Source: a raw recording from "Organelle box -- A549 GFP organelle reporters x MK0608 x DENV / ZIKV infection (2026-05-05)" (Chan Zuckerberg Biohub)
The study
Live A549 human lung adenocarcinoma cells carrying one GFP organelle marker and one mCherry virus reporter are imaged in 3D every 6 h, with or without dengue or Zika virus, and with MK-0608 (an inhibitor of viral genome replication) or DMSO vehicle.

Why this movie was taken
It is one of many fields in a systematic collection, not chosen for what it shows. These cells received Zika virus and DMSO; companion fields with this marker are uninfected, with DMSO or 30 uM MK-0608. Top left: GFP-SEC61B (endoplasmic reticulum), maximum projection that may not span the full cell depth. Top right: label-free phase, one plane. Bottom left: mCherry pAL17, a ZIKV translocation sensor; from general knowledge, not the record, such sensors are ER-anchored and move to the nucleus when cut by the viral protease. Bottom right: merge, GFP green, mCherry magenta. Four frames, 0, 6, 12 and 18 h after the first; filming began a few hours after virus addition, dose not given. 0.353 µm per pixel. Spinning disk; gamma 0.7, fixed contrast, bright parts may saturate; no bleaching, drift or focus correction. Cells can move, divide or detach unseen between frames.

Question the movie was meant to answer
Do the ER marker, the sensor's distribution and cell appearance change over time in a Zika-exposed well, and if so, how and in which cells?

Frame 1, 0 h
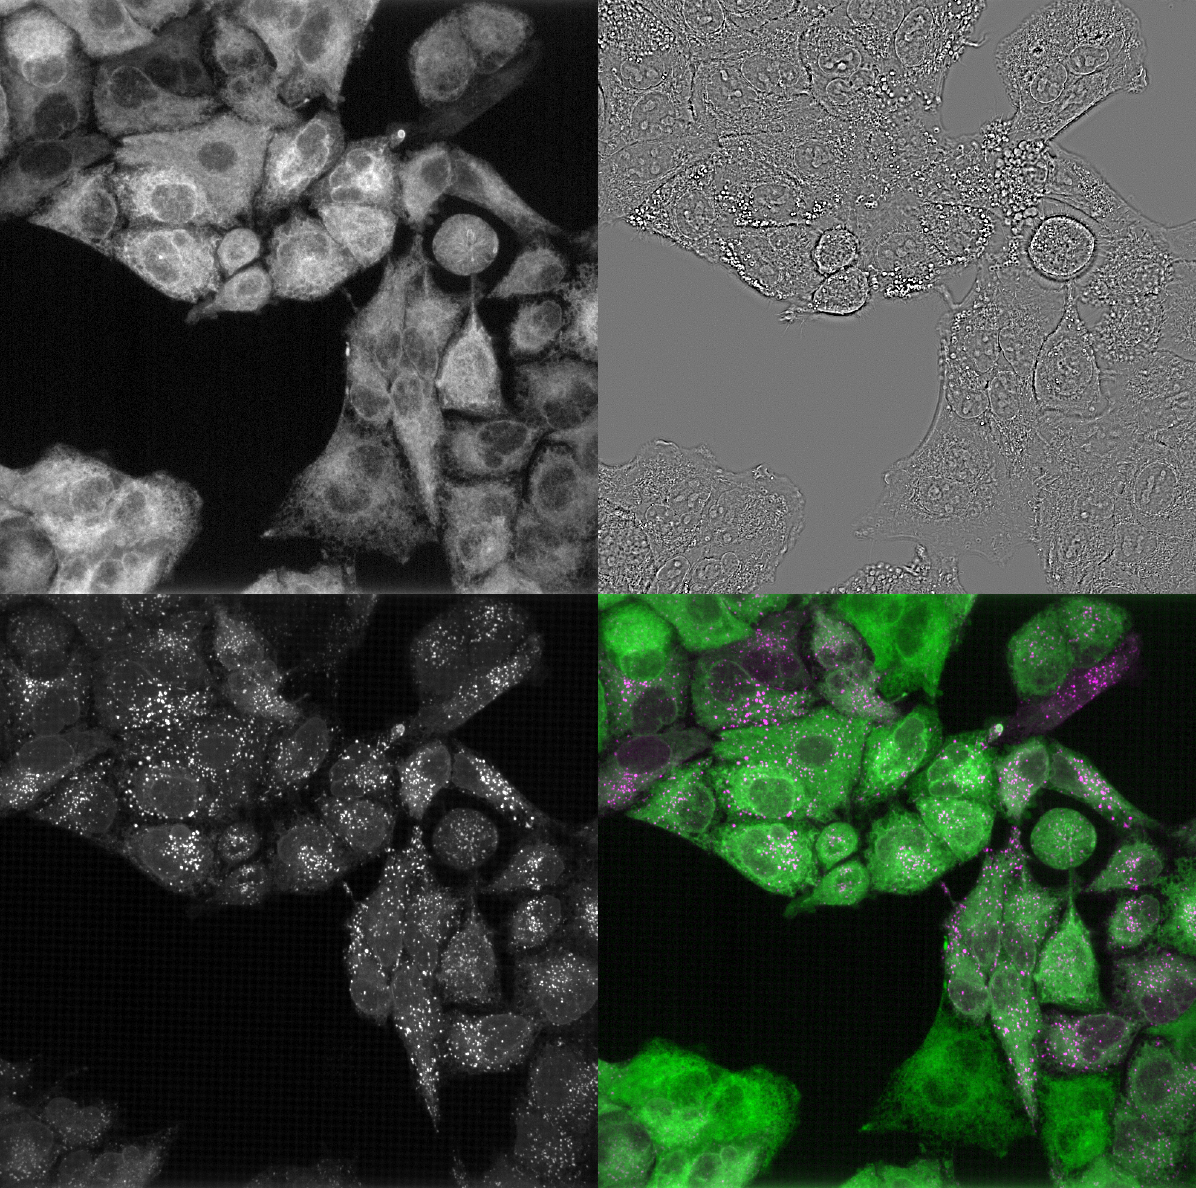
These A549 cells carry an ER that is continuous from the nuclear envelope to the periphery, where SEC61B, a subunit of the protein-import translocon, sits in its membrane. Zika virus depends on this organelle: in other work, its RNA is translated into a polyprotein at the ER, viral proteins remodel the membrane into replication compartments, and the NS2B-NS3 protease cuts the polyprotein. The sensor exploits that last step, since cleavage should free mCherry to enter the nucleus. With only DMSO present, replication is unrestrained.

For now the ER looks ordinary. SEC61B outlines nuclear envelopes and fades into a lacy network in spread cells, brighter around some nuclei, with no large juxtanuclear mass that clearly marks infection. The sensor shows a weak diffuse or rim signal plus many cytoplasmic puncta, and no nucleus is clearly filled, so protease activity is not yet evident. The puncta are probably aggregates or mCherry held in lysosomes, which tolerates acid, rather than viral structures. Expression of both proteins varies: some spread cells have almost no sensor and could not report infection.

The cells are attached in islands. One large round cell lacks a nuclear outline and has radiating ER lines, so it is probably in mitosis; two small rounded neighbours may be recent daughters.

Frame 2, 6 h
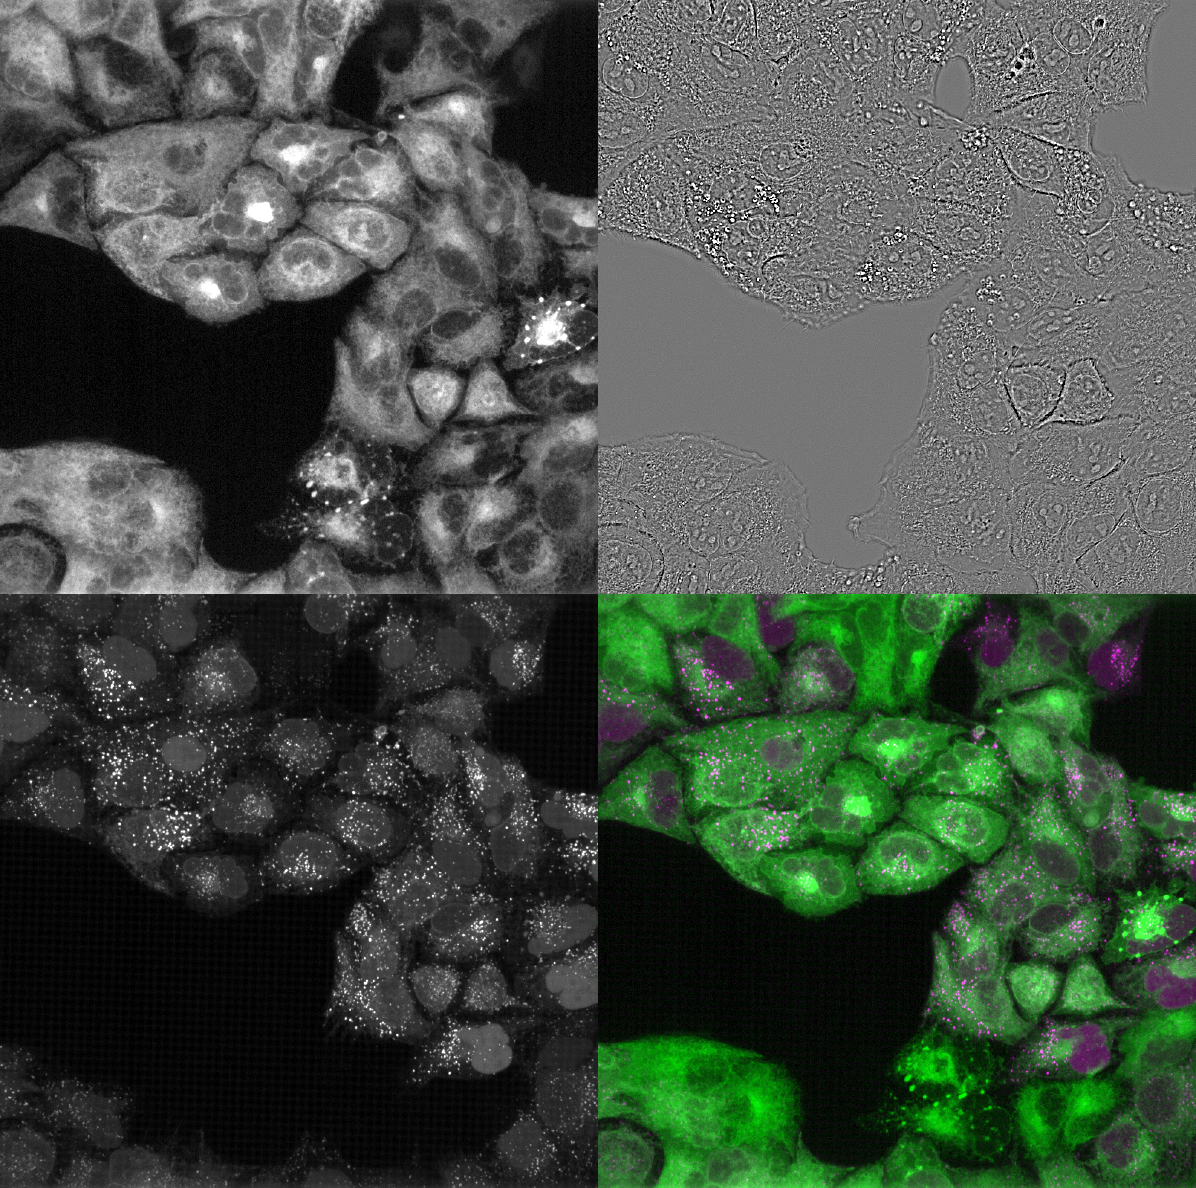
Zika protease is now probably active in many of these cells, and their ER is being reorganised. About half of the nuclei in sensor-expressing cells now hold clearly more mCherry than the cytoplasm around them, a state absent from uninfected companion cells, as expected if NS2B-NS3 has cut the sensor free. Most filling is still modest, and the puncta, which uninfected cells also carry, persist. Several cells have gathered SEC61B into a dense mass beside the nucleus, with indented or lobed nuclear outlines curving around it. In other Zika-infected cells SEC61B marks a similar dense perinuclear crescent that holds viral RNA (PMC7708840).

The two responses are not in step: one large spread cell has a filled nucleus but a fairly even ER, so cleavage may be detectable before gross remodelling. The strongest ER change, bright clumps in a thinned network, includes the place where sensor-poor spread cytoplasm with two nuclei stood, which may be infected but unable to report. Uninfected companion cells with the same SEC61B construct make no such clumps, so overexpression alone is a poor explanation; stress remains possible.

Cells remain attached without widespread death. The mitotic sphere is gone and its daughters cannot be identified. Two compact, SEC61B-bright neighbours lie where a pointed cell of similar brightness stood, about 50 µm from the sphere's position, so they are more probably that cell's daughters.

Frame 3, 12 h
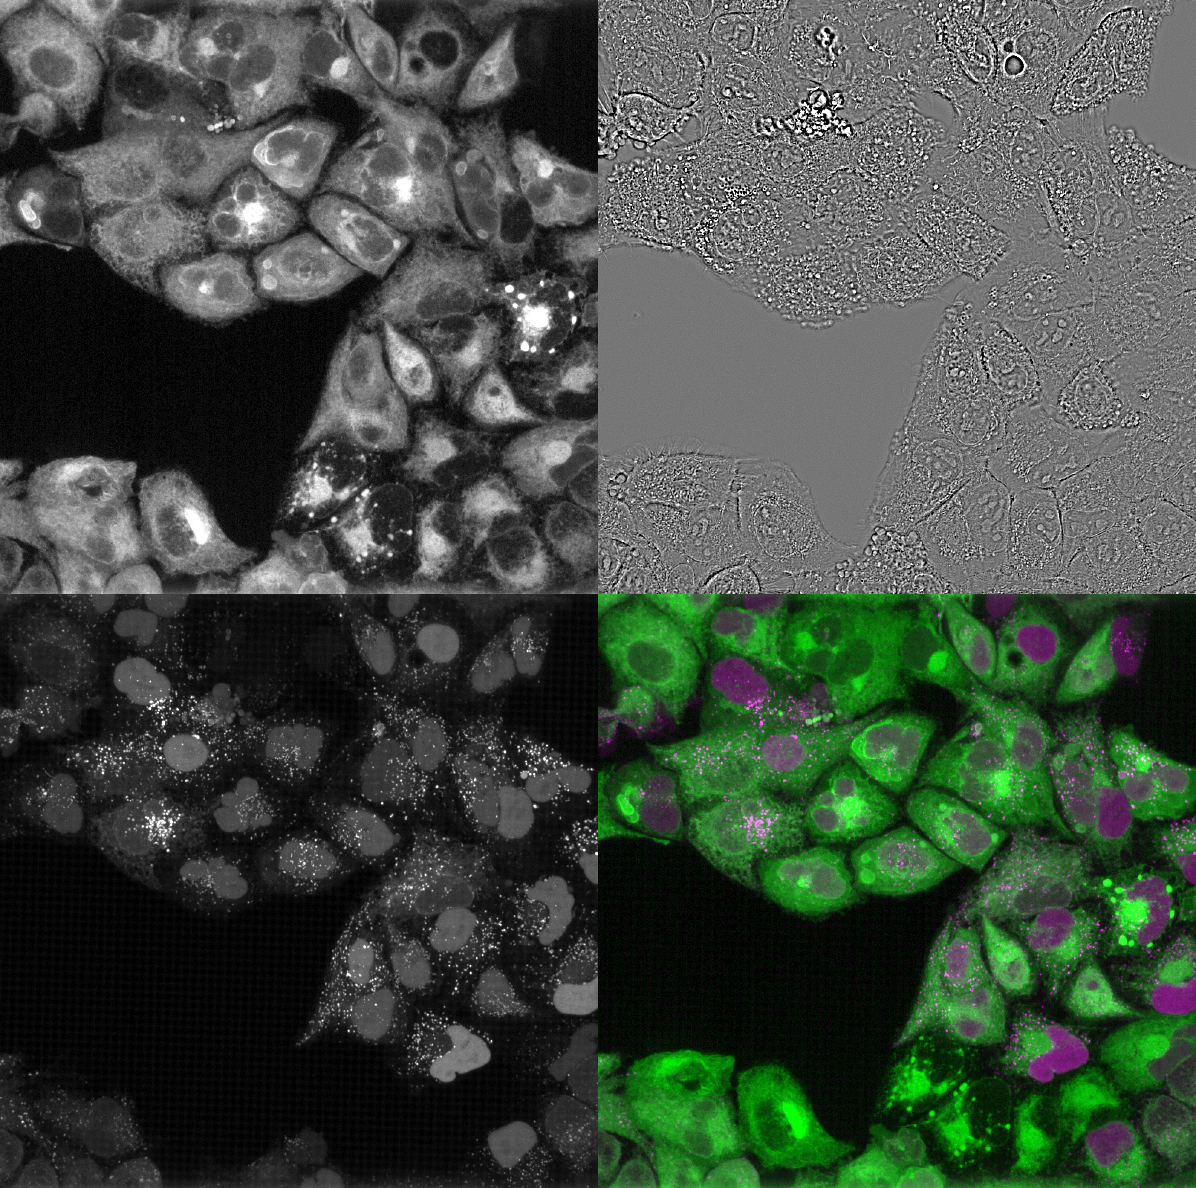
Zika infection appears to be advancing from protease activity into extensive ER remodelling. Roughly three quarters of the nuclei examined in sensor-expressing cells are now filled with mCherry, some strongly, while the diffuse cytoplasmic signal has fallen, as expected if NS2B-NS3 keeps releasing the ER-bound pool. The puncta persist but are dimmer. SEC61B membrane now forms compact spheres, dense juxtanuclear masses and, in one cell of the upper island, bright curved bands along the nucleus. These are probably stacked or convoluted ER. Uninfected companion cells with the same construct do not form them, so SEC61B overexpression is unlikely to be enough, although it could add to the packing. Many nuclei are lobed or crescent-shaped around the masses, suggesting that they are being displaced.

In the right-hand cell with clumped ER, the peripheral clumps have grown, perhaps by fusion, beside a crescent-shaped, mCherry-filled nucleus. This strengthens the case for infection there; the sensor-poor pair at the island margin remains untestable, as does a sensor-dim cell of the lower-left island with a new bright mass. The large spread cell combines one of the brighter nuclei with a fairly even ER, so remodelling does not follow cleavage on a fixed schedule.

Most cells remain attached, but a cluster of refractile blebs on the upper island may be a dying cell, one cell contains large vacuoles, and a cell at the right-hand edge is vesiculated.

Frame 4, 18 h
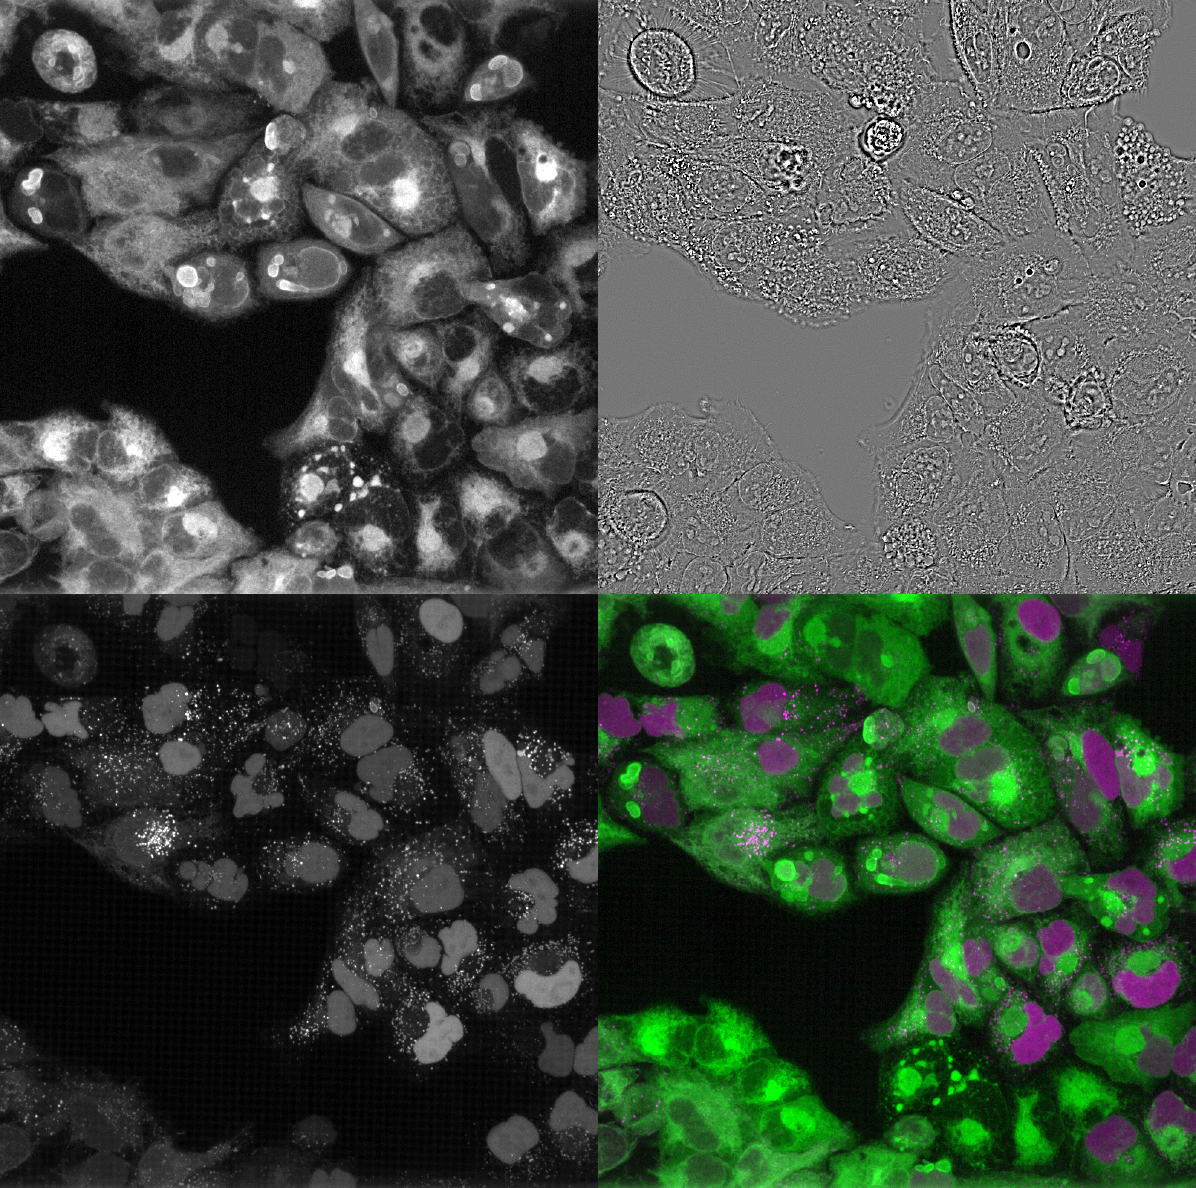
Infected A549 cells seem to be consolidating their remodelled ER, with one probable death. Nearly every nucleus examined in sensor-expressing cells is now filled with mCherry, while their diffuse cytoplasmic signal and puncta have dimmed further. Many SEC61B masses have become rounder bodies with bright rims, as in the two compact cells at the upper island's lower edge. This suggests membrane coiling into whorls, which GFP-SEC61B marks in ER-stressed cells without its overexpression promoting them (PMC8026990), though the projection cannot show their layers. Lobed nuclei remain common but not clearly more so; one of the two compact cells has a lobed nucleus, while the other's is smoothly rounded.

The change is not uniform. In the right-hand clumped cell the central mass has shrunk to under half its bright area. The sensor-poor pair keeps its clumps, and several cells in the sensor-dim lower-left island now hold dense perinuclear masses, so ER change spreads where the reporter is nearly silent. The large spread cell keeps a largely even ER despite nuclear mCherry, and the cell with clustered puncta still lacks nuclear filling.

The banded cell is no longer recognisable; a small, refractile round cell with a SEC61B cap beside its former position is probably that cell shrinking and dying. The vesiculated cell at the right-hand edge has gained more and larger vesicles. A sensor-dim spread cell has rounded up, with retraction fibres and a centre excluding both markers, so it is probably in mitosis.

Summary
Zika builds its replication machinery on the host ER, and its protease there should release mCherry from the sensor into the nucleus. At 0 h, SEC61B marked ordinary ER networks and nuclear envelopes, and no nucleus was clearly filled with mCherry. By 6 h about half of the nuclei examined in sensor-expressing cells were filled, mostly modestly, so the protease was probably active, and several cells had gathered SEC61B into masses beside the nucleus. By 12 h about three quarters were filled, and ER membrane had formed spheres, clumps and curved bands, with nuclei bending around them. By 18 h nearly all were filled, and many masses had become rounder bodies with bright rims, probably coiled or stacked ER.

Cells did not progress together: a large spread cell kept largely even ER despite a filled nucleus from 6 h onward. Most cells stayed attached. One or two probably died late, while a sensor-dim cell was probably in mitosis at 18 h.

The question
Yes, all three features change. The sensor shifts from puncta with weak diffuse or rim signal (0 h) to nuclear filling in many cells (6 h), then in most sensor-expressing cells (12 and 18 h), while its cytoplasmic signal falls. SEC61B moves from networks into masses (6 h), then compact or rimmed bodies (12 and 18 h), often in cells with filled nuclei. Appearance changes less: lobed nuclei, vacuoles and a few possible deaths; vesiculated cells occur from 0 h and in uninfected wells. Sensor-poor cells also remodel ER, but their infection cannot be read. Two other fields of this well show the same sequence, whereas three uninfected companion fields, two with DMSO and one with MK-0608, show neither widespread nuclear filling nor SEC61B masses over 18 h. That links the changes to Zika exposure, though each condition is a single well. No infected MK-0608 field was available, so dependence on replication is untested, and 6 h gaps hide the order in most cells.

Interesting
1. Protease readout and ER remodelling separate. The large spread cell has a filled nucleus from 6 to 18 h but largely even ER. Its nucleus is among the brighter ones at 12 h, so weak cleavage is an unlikely reason; it may resist membrane rearrangement. I am fairly sure of the pattern, not the cause. Test: hourly imaging, then staining for NS3 and double-stranded RNA in the same cells.

2. SEC61B bodies acquire bright rims, and many cells with masses have lobed nuclei, though lobing does not clearly deepen from 12 to 18 h. Whorled ER may press on the nucleus. Overexpressed SEC61B alone is unlikely to explain the bodies, since uninfected cells with the construct lack them and its overexpression did not promote stress-induced whorls elsewhere (PMC8026990). I am confident of the bodies, unsure of the force or structure. Test: correlative electron microscopy and photobleaching recovery.

3. Sensor puncta fade: their average contrast falls by about 40% here and 30% in another infected field, but by only 3 to 6% in three uninfected fields. Bleaching is therefore unlikely to explain it. Cleavage or reduced sensor synthesis could deplete their supply, although one cell keeps a bright cluster without nuclear filling. My confidence is moderate to high in the fading, low in its cause. Test: add a lysosome marker and try a cleavage-resistant sensor.

